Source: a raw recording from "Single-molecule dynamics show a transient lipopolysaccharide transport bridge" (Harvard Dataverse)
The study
The authors follow single dye-labelled subunits (LptA, B, C, D or E) of the machine that carries LPS from the inner to the outer membrane, in bacteria inferred to be live Escherichia coli, using TIRF, which lights only the cell side next to the coverslip.

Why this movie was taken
It is one of many recordings made for tracking, with uninduced controls. Cells carry arabinose-inducible LptC(G153R), a mutant with disrupted LptA binding, here induced (concentration unknown). Whether the labelled LptC is wild type or mutant is not stated. Yellow to white: labelled LptC, anchored in the inner membrane. Blue: cell bodies, from one inverted phase-contrast still taken about 29 s earlier and repeated in every frame, so it cannot show change and may be offset. 150 frames, 0.10 s apart, 0 to 15.2 s of a 51 s recording; no stimulus during it. Spot-rich 30.7 µm crop, 0.080 µm per pixel, smoothed, static background subtracted, fixed contrast; no bleach or drift correction. Spots can vanish by bleaching, blinking or leaving the lit zone; some may be dye on glass. Brightness and spot counts are not comparable between movies.

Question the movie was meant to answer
How do LptC spots behave over time, moving or staying in place, when LptC(G153R) is induced?

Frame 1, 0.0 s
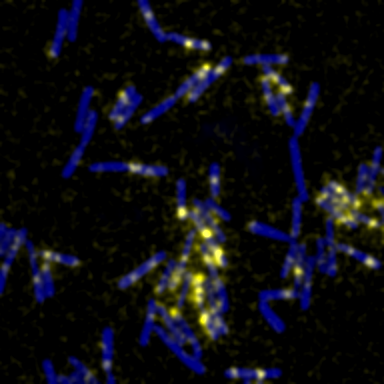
These rod-shaped bacteria, inferred to be *E. coli*, must move newly made LPS from the inner membrane, across the periplasm, to the outer surface. Other work shows that the ATP-driven LptB2FG complex extracts LPS and passes it to LptC, whose single helix anchors it in the inner membrane. LptC's periplasmic domain hands the LPS on to LptA, which forms a bridge to LptD/E in the outer membrane. An LptC built into a complete bridge should be tethered at both membranes and barely move, whereas an unbridged one should wander within the inner membrane. G153R weakens the LptA grip, so tracking labelled LptC tests how far bridging holds it in place, though whether the labelled copies are themselves mutant is not stated.

At this moment most isolated cells show one to a few discrete LptC spots along the body or near a pole, and some show almost none, consistent with sparse labelling or few copies in the lit zone. Crowded groups carry much brighter patches, probably several molecules or overlapping cells blurred together, and some signal lies outside the earlier cell outlines, perhaps dye on glass or offset. One frame cannot separate bridged from free LptC; persistence and displacement in coming frames will.

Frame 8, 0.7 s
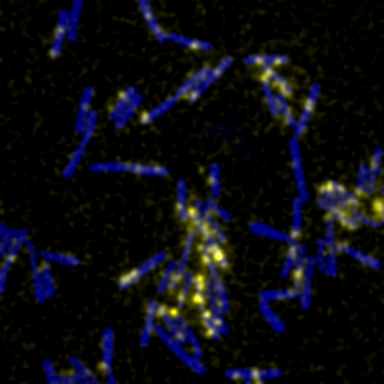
LptC is already showing two behaviours within 0.7 s: some copies hold position while others shift or vanish. A compact spot at the edge of the large central cell group stays within about a spot width throughout, as bridged, doubly tethered LptC would. It lies about 0.25 µm outside the nearest cell outline, however, so dye stuck on glass is at least as likely unless the earlier outline is slightly off. Near the tip of one long rod, a spot appears within the first 0.2 s and remains there, so LptC probably moved in along the membrane or into the lit zone. At the pole of another rod, a spot persists to about 0.5 s and is then lost, by bleaching, blinking or leaving that zone.

Elsewhere, patches within the crowded cells rearrange from frame to frame. A single-helix test protein diffuses at about 0.4 µm²/s in the E. coli inner membrane (PMC4276291), and larger assemblies go more slowly. Even at a cautious 0.1 µm²/s, free LptC would cover roughly half a micrometre in this time, so such reshuffling fits unbridged copies. Crowding prevents following individual molecules there, and this recording alone cannot assign any of it to G153R.

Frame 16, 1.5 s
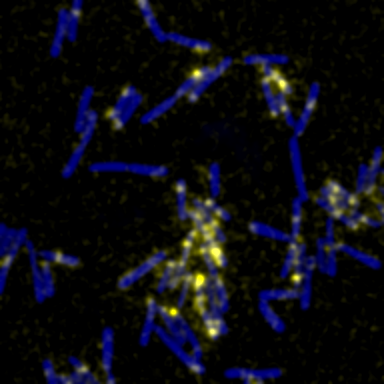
LptC keeps showing both behaviours, and the stationary copies are becoming easier to recognise. The compact spot at the edge of the central cell group has now held its place for 1.5 s, long enough for an unbridged copy at the rate assumed earlier to have drifted visibly. It fits doubly tethered LptC, though stuck dye remains possible. Between the paired rods above, a spot appears at about 1.0 s and stays put, dimming briefly; another settles at a short rod's pole, where the curved membrane could also confine it.

Elsewhere LptC is fleeting: a polar spot on an isolated rod lasts to 1.2 s, then is lost by bleaching, blinking or escape. On the long isolated rod, two copies about 2 µm apart are visible together at 0.9–1.0 s, one near an end and one at mid-cell. The end copy mostly goes dark at 1.1 s and the mid-cell copy follows by 1.4 s. Their coexistence shows that this is separate molecules switching off, not one molecule crossing the cell.

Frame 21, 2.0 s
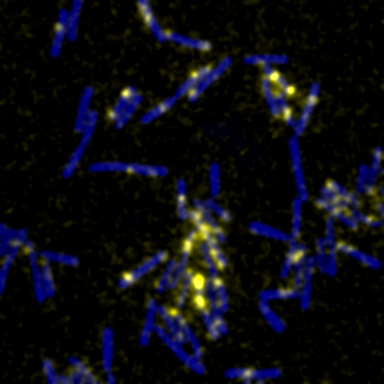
LptC is still split between held and mobile or short-lived copies. The compact spot at the central group's edge has now stayed in place for 2 s, against roughly 0.9 µm expected for free diffusion at the rate assumed earlier, so it is tethered or is dye on glass. Inside the group, another bright focus persists at a cell tip. The second focus about 1.6 µm below it, bright at 1.0–1.2 s and then dimmed, returns at nearly the same place by 1.8 s. Copies blinking or replacing one another at that site explain this better than a fresh capture.

In the cell cluster near the paired rods, one patch separates into two spots. One shifts about 0.8 µm, mostly by 1.7 s, then holds position, which fits brief diffusion followed by arrest, or a swap of visible molecules. A spot appears abruptly near an isolated rod's pole at 1.8 s and remains, while one in the neighbouring chain of cells vanishes after 1.7 s. Such single-frame changes cannot distinguish unbinding from bleaching or blinking.

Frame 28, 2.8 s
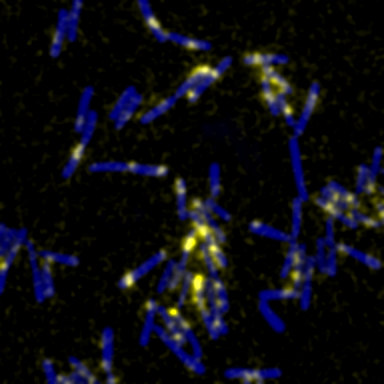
LptC's held state looks durable at a few sites and short-lived at others. The compact spot at the central group's edge has now stayed for 2.8 s, and the brighter focus inside the group also persists, as tethered LptC or stuck dye would. The second focus beside it weakens again from 2.4 s, so copies at that site come and go or blink within about a second.

In the cluster near the paired rods, the two spots also do not last. The one that had shifted and stopped is lost after about 2.1 s, and its neighbour disperses between 2.7 and 2.8 s. In the curved chain, a smear condenses into a compact spot at 2.3–2.6 s, then broadens again, probably mobile LptC pausing briefly or molecules crossing. The focus near the pole of the rod beside the central group, present since 1.8 s, has now lasted 1 s. It wanders within about half a micrometre, so curvature could be confining free LptC there rather than a bridge holding it.

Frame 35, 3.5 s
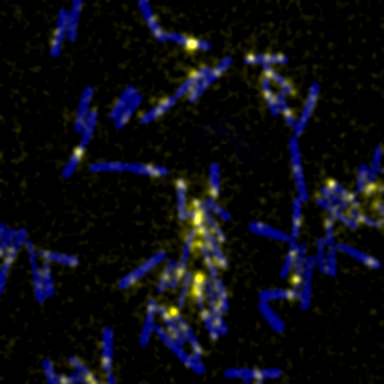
LptC is still divided between held and mobile or short-lived copies, and new sites now join the held class. In the curved chain, a compact spot sharpens at 3.1 s, stays within about a spot width and brightens to 3.5 s. A diffusing copy may have been captured there, but steady brightening could also mean more labelled molecules arriving or better illumination. In a sparsely labelled long rod, where crowding is no problem, a spot seen since about 2.6 s also stays near mid-cell to 3.5 s, so polar confinement cannot explain it. The compact spot at the central group's edge and the brighter focus inside it have now held for 3.5 s.

Elsewhere, LptC near the pole of the long isolated rod moves inward in small steps, about 0.8 µm between 3.1 and 3.5 s. This is the clearest movement so far, and it is within reach of a free single-helix protein at 0.4 µm²/s (PMC4276291). A bright patch in the central group breaks up by 2.9 s, fitting free LptC. Bright signal at the pole of the rod beside it lasts to 3.2 s, then largely disappears by 3.3 s, through bleaching, blinking or departure.

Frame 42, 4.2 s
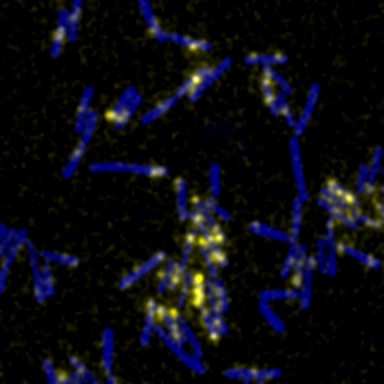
LptC's newest apparent capture proves brief. In the curved chain, the compact spot stays in place to 3.7 s but has mostly faded by 3.9 s, so I put it in the durable class too early. The rapid loss, after about 0.6 s held there, fits a few dyes bleaching or blinking as well as LptC letting go and diffusing away, so it gives no bridge lifetime.

At the central group's edge the compact spot has now held for 4.2 s, as has the focus inside. Tethered LptC or stuck dye still explains both, although a patch beside the inner focus strengthens from 3.9 s, probably as more visible copies gather or overlap there. Higher in the group, another bright focus holds to 4.1 s, then falls sharply by 4.2 s.

On the nearly empty short paired rods, LptC signal becomes distinct at 3.9 s and concentrates at one pole by 4.1–4.2 s. That fits a mobile copy exploring the membrane, with polar curvature perhaps confining it.

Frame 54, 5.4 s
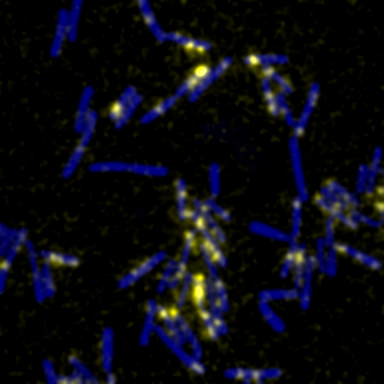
LptC keeps only a few lasting positions while most copies rearrange within a second. The compact spot at the central group's edge and the focus inside have now held for 5.4 s, as tethered LptC or stuck dye would. The patch beside the inner focus has also stayed since 3.9 s, rounding up by 4.6 s and stretching again by 5.2 s, so it probably holds several copies.

On the short paired rods, LptC spreads from the pole over several positions by 4.4 s, then refocuses about 0.5 µm away along the cell side by 5.2 s. Dim signal lingers near that spot throughout, so copies replacing one another fit as well as one diffusing molecule; polar confinement is not needed.

In the bent pair of rods near the upper edge, which is the curved chain described earlier, a spot stays bright to 5.0 s with a neighbour about 0.9 µm away from 4.4 s. It then resolves into two spots about 0.7 µm apart from 5.1 s, so several copies share this arm and their paths cannot be separated. The long isolated rod's polar signal fades after 4.4 s and is gone by 5.2 s, through bleaching, blinking or departure.

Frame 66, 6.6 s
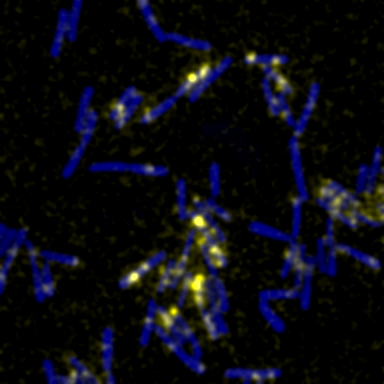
LptC at the central group's edge has now held position for 6.6 s, when free diffusion at the assumed rate would have carried it about 1.6 µm. It dims at 5.6 s and recovers by 6.0 s without moving, so dye blinking or changing neighbours probably altered its brightness; stuck dye is still not excluded. The focus inside the group also holds, but the patch beside it shrinks after 6.0 s as its copies bleach, blink or disperse. Higher in the group, signal gathers into a compact focus from 6.0 to 6.4 s and stays, at the place where an earlier focus was lost at 4.2 s. That could be a preferred site or repeated overlap of cells.

Holding away from the pole is clearer in the isolated rod beside the group. Its faint, spread LptC concentrates by 6.1 s and then stays within about 0.4 µm to 6.6 s, while a second, weaker copy appears nearer the other end and makes the signal look smeared at 6.4 s. In the sparsely labelled long rod, the mid-cell spot that went mostly dark after 4.5 s is back at the same place from about 5.2 to 6.4 s, as a blinking held copy or a reused site would be. In the bent pair, the two spots merge into one by 5.8 s, fade at 5.9 s and are gone by 6.2 s.

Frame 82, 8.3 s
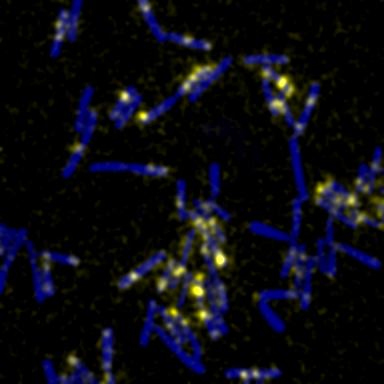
LptC's apparent captures again end abruptly while two sites endure. The compact spot at the central group's edge has now held for 8.3 s, though dimmer at the end, as tethered LptC or stuck dye would. The possible capture higher in the group kept its place until 8.2 s, about 2 s after forming, but by 8.3 s mostly diffuse signal remains. A spot on the paired rods above likewise holds to 8.0 s, then gives way to a spread patch. Both fit LptC released into free diffusion, but bleaching that exposes dimmer neighbours would look similar.

The inner focus now separates into parts. A small spot at the cell tip stays fixed but dims, while the column along the cell beneath it stretches by 7.4 s and resolves into several foci by 7.8 s, the brightest about 1 µm from the tip. One lasting site and several changing copies along the same cell explain this best. On the short paired rods, signal splits at 7.8 s, then refocuses near the opposite end, fitting mobile LptC or a second copy brightening. Lower in the group's flank, another focus sharpens from 7.8 s and remains, too recent to call captured.

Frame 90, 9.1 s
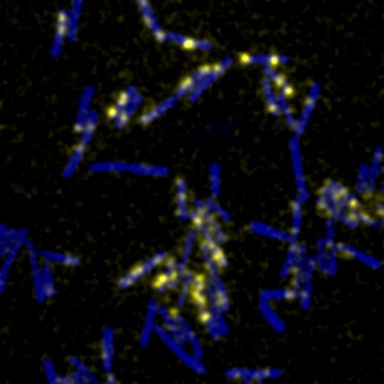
LptC becomes concentrated at new sites on cells that were nearly dark, while older foci disperse. On the short rod beside the chain, two spots about 2.4 µm apart are distinct by 8.6 s, one at the pole and one along the body, and both keep their places to 9.1 s. In the bent pair, faint spread signal gathers into one focus from 8.5 s that brightens without moving, within about 0.2 µm of the place that held a focus at 3.1–3.8 s. A reused site would look like this, though two chance pauses in so short a cell are also possible. Half a second is too short to call any of these captures: free LptC at the assumed rate would cover only about 0.45 µm, and several labelled copies may overlap.

At the pole of the rod extending from the upper paired cells, a focus holds to 8.8 s, then weakens and smears along the membrane by 9.1 s. That fits release or the end of polar confinement, though bleaching could expose fainter neighbours. The long isolated rod's polar signal instead disappears between 8.7 and 8.8 s, without a visible path. The compact spot at the central group's edge remains fixed but drops to a dimmer level from about 8.7 s, while the inner focus stretches again, supporting several copies there.

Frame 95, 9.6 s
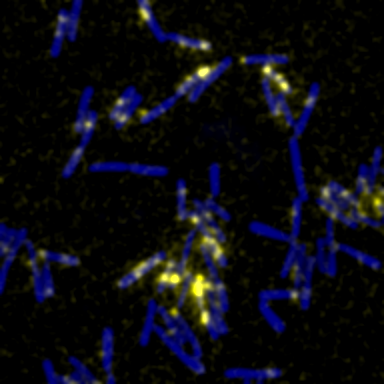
LptC's newest apparent captures have already come apart, which fits mobile copies pausing or crossing better than lasting bridges. In the bent pair, the focus that formed from 8.5 s holds to 9.2 s, then splits along the membrane at 9.3–9.4 s, as released or overlapping copies would. A polar spot about 1.2 µm away is already visible at 9.2 s and brightens by 9.6 s, so it is probably another copy rather than the same one arriving. The other arm of the pair also brightens at 9.2–9.6 s. On the short rod beside the chain, the body spot spreads by 9.2 s and the polar spot is largely lost by 9.4 s, perhaps by bleaching or blinking.

Within the central group, the inner column condenses and brightens from 9.4 s, probably as several copies overlap. In its flank, brightness passes from one focus to another roughly 0.8 µm away, but both coexist from 9.3 s, so this need not be one moving molecule. Only the compact edge spot, dimmer since 8.7 s, and the small spot at the tip of the inner column have held from the start, now 9.6 s.

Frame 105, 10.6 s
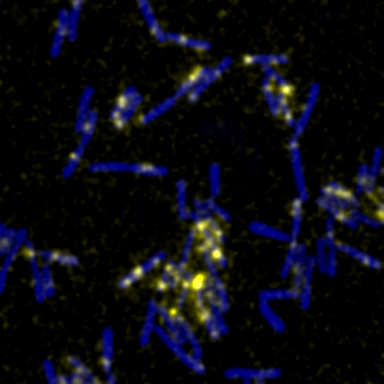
LptC's copies keep exchanging between compact and spread states within about half a second, while the spot at the central group's edge holds for 10.6 s. That spot, dim since about 8.7 s, is dimmest at 10.1 s and recovers by 10.6 s in the same place; blinking or changing neighbours could cause this, and tethered LptC or stuck dye still fits.

The clearest mobile copy so far is on the long isolated rod, which had been nearly dark. A spot appears near mid-cell at 10.0 s and travels about 0.7 µm toward one pole by 10.5 s in small successive steps, then broadens as other copies become visible. That fits a membrane protein diffusing freely. In the isolated rod beside the group, spread LptC gathers into a mid-cell focus by 9.9 s that stays until about 10.7 s. Mid-cell arrest cannot be polar confinement, so this is probably a pause, brief binding or overlapping copies.

In the group's left flank, a bright focus holds to 9.9 s, weakens and is lost by 10.3 s. The inner column shortens into one compact focus, probably as its several copies regroup or some go dark.

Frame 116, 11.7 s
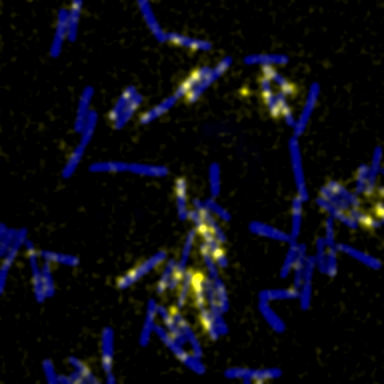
LptC still exchanges quickly between compact, spread and dark states, while the edge spot of the central group has held for 11.7 s. A bright spot outside every cell outline, seen from 11.6 s near the upper cluster, is probably dye on glass, so stuck dye remains a real alternative for that fixed spot.

On the long isolated rod, LptC continues about 0.6 µm further toward the pole from 10.7 to 11.2 s and is mostly gone by 11.3 s, so this copy was moving until it bleached or left. A second spot about 3 µm away in the same rod, visible from 10.9 to 11.4 s, hardly moves over that time. A nearly dark short rod at the top of the group gains signal stretched along half its length at 11.7 s, as LptC diffusing along the membrane would.

Just inside that end of the group, a focus tightens by 11.0 s and keeps its place, a possible capture or overlapping copies. The inner focus grows a tail by 11.0 s that ends in separate bright points, so its earlier shortening was temporary and several copies still fit best.

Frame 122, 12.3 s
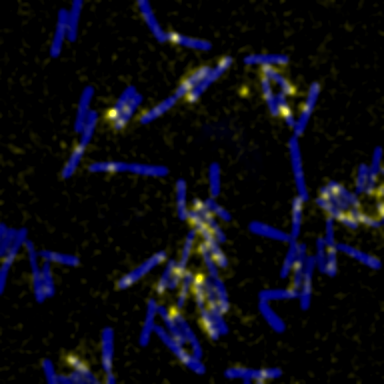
LptC in the inner column loses its broad part between 11.8 and 11.9 s, leaving the small fixed spot at the cell tip with a second, weaker one about 1 µm away until 12.1 s. The column's brightness had swung by a similar amount just before, so this is probably turnover among several copies, by blinking, bleaching or departure, and not one complex changing state. The central group's edge spot has held for 12.3 s and brightens again after 11.9 s. The spot outside the cells also stays fixed while flickering, so the edge spot's earlier dips do not distinguish tethered LptC from stuck dye.

Elsewhere LptC remains transient. On the short rod at the top of the group, signal gathers at 11.8 s, stretches again and is lost by 12.2 s, as a mobile copy bleaching or leaving would. The possible capture just inside that end kept its place for nearly a second before it weakens at 11.9 s, refocuses and spreads again, favouring overlapping mobile copies. In the bent pair, two spots give way to one near the cell junction by 12.0 s, too recent to call held.

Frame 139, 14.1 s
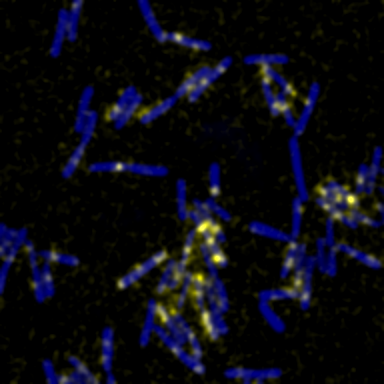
LptC at the central group's edge, or the dye there, drops to about two-thirds of its brightness: the spot is bright to 13.8 s, and from 14.0 s it is dimmer but still distinct at the same place. It sat at a similar level at 8.7–10.5 s, so one of a few dyes blinking or bleaching fits better than release. The spot outside the cells, probably dye on glass, fades between 12.6 and 13.0 s, so loss of brightness does not separate tethered LptC from stuck dye.

The inner focus remains fixed, while a second compact focus about 1.3 µm away sharpens by 13.3 s and fades after 13.8 s. Several short-lived neighbours, rather than one complex, still fit.

In the long isolated rod, one copy drifts slowly, about 0.6 µm from 12.3 to 14.0 s, as a slow inner-membrane complex might. While it dims at 13.3–13.5 s, another copy shines about 3 µm away near the opposite pole. Both are visible at 13.2 and 13.6 s, so this is two molecules and not one jumping. The rod beside the group gains a polar focus by 13.5 s that weakens as signal spreads along the body, as mobile LptC might.

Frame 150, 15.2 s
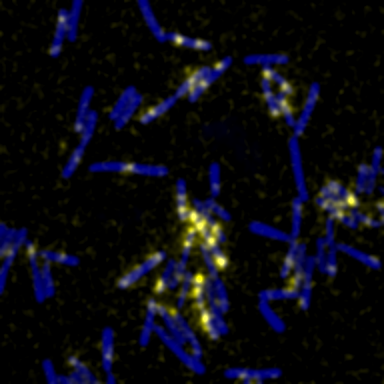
LptC remains split between fixed foci and quickly reshuffling copies. The inner focus keeps its place, while a neighbouring focus lies about 2 µm from it at 14.5 s and only about 1 µm by 15.2 s, closing the gap in small successive steps. That fits a mobile copy drifting along a cell, though turnover among several copies could mimic it. At the group's upper end, signal condenses by 14.7 s, then spreads into several foci and reaches a nearly dark short rod by 15.2 s.

The edge spot keeps its place at the dimmer level reached by 14.1 s and has not recovered by 15.2 s, so whether it blinked or lost a dye for good is open. A spot just outside the upper cluster also flashes at 14.3–14.6 s, so probable stuck dye can blink too.

Most LptC copies are therefore mobile or brief and a few sites endure; this recording alone cannot assign either behaviour to G153R.

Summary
LPS travels from the inner membrane to the outer across a protein bridge. Other work shows that LptB2FG extracts it and passes it through LptC to LptA and then LptD/E. A bridged LptC should be nearly immobile, and an unbridged one should diffuse within the inner membrane; a single-helix test protein does so at about 0.4 µm²/s in E. coli (PMC4276291).

Over 15.2 s most visible LptC was mobile or short-lived, alternating between compact foci, spread signal and darkness. Apparent captures lasted about 0.5–2 s: in the bent pair, also called the curved chain (3.1–3.8 and 8.5–9.2 s, at nearly the same place), and high in the central group (6.1–8.2 s). In one sparsely labelled long rod, a mid-cell spot held from 2.6 to 4.5 s and was back at about 5.2–6.4 s.

Two bright sites lasted throughout. The edge spot of the central group never moved, but lies about 0.25 µm outside the cell outlines; it dimmed at 8.7–10.5 s and again from 14.0 s to the end. The inner focus is a fixed spot at a cell tip, with several changing copies along the cell beside it.

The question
This movie answers it partly. With LptC(G153R) induced, LptC shows both behaviours: a few sites stay put while most signal shifts, spreads or disappears within about two seconds. Movement is best seen on the long isolated rod, where one copy went about 0.8 µm inward at 3.1–3.5 s and another about 1.3 µm at 10.0–11.2 s. The best holding inside an isolated cell is the mid-cell spot at 2.6–4.5 s.

The edge spot is probably stuck dye: signal well away from cells also stayed fixed, here for about 1 s (11.6–12.6 s) and in other recordings of this series for most of 15 s. Disappearances give no bridge lifetimes.

Two uninduced recordings show the same mixture. Their foci keep their place over 0.5 s slightly more often (35–39% against 25–34% in four induced recordings, corrected for chance and relative to one frame). They also hold two to four foci inside cells for most of the movie, against none or one. This is the direction expected if G153R frees LptC, but the recordings are few, labelling density differs and parts of single fields overlap between conditions, so it is only a hint. The labelled copy's identity is also unknown.

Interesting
1. LptC returns to particular sites. In the isolated bent pair, foci at 3.1–3.8 and 8.5–9.2 s lie within about 0.2 µm of each other. High in the central group, foci at about 3.3–4.1 and 6.1–8.2 s do the same. This could mark preferred bridge sites, or chance in short or overlapping cells. Low confidence; co-labelled LptD would test whether returning foci meet outer-membrane partners.

2. Cells differ strongly in LptC signal. The central group stays bright, while one arm of the V-shaped pair is dark almost throughout. Uneven expression, dye entry or contact with the glass could explain it. Moderate confidence in the difference, low in its cause; a second expression reporter and whole-cell illumination would help.

3. LptC may pause away from poles, as in the isolated rod beside the group (6.1–7.1 and 9.9–10.7 s). This could be brief binding to LptB2FG or to remaining LptA, or chance overlap. Low confidence; sparser labelling, faster imaging and comparing dwell times with and without LptA depletion, against fixed-cell bleaching times, would test it.

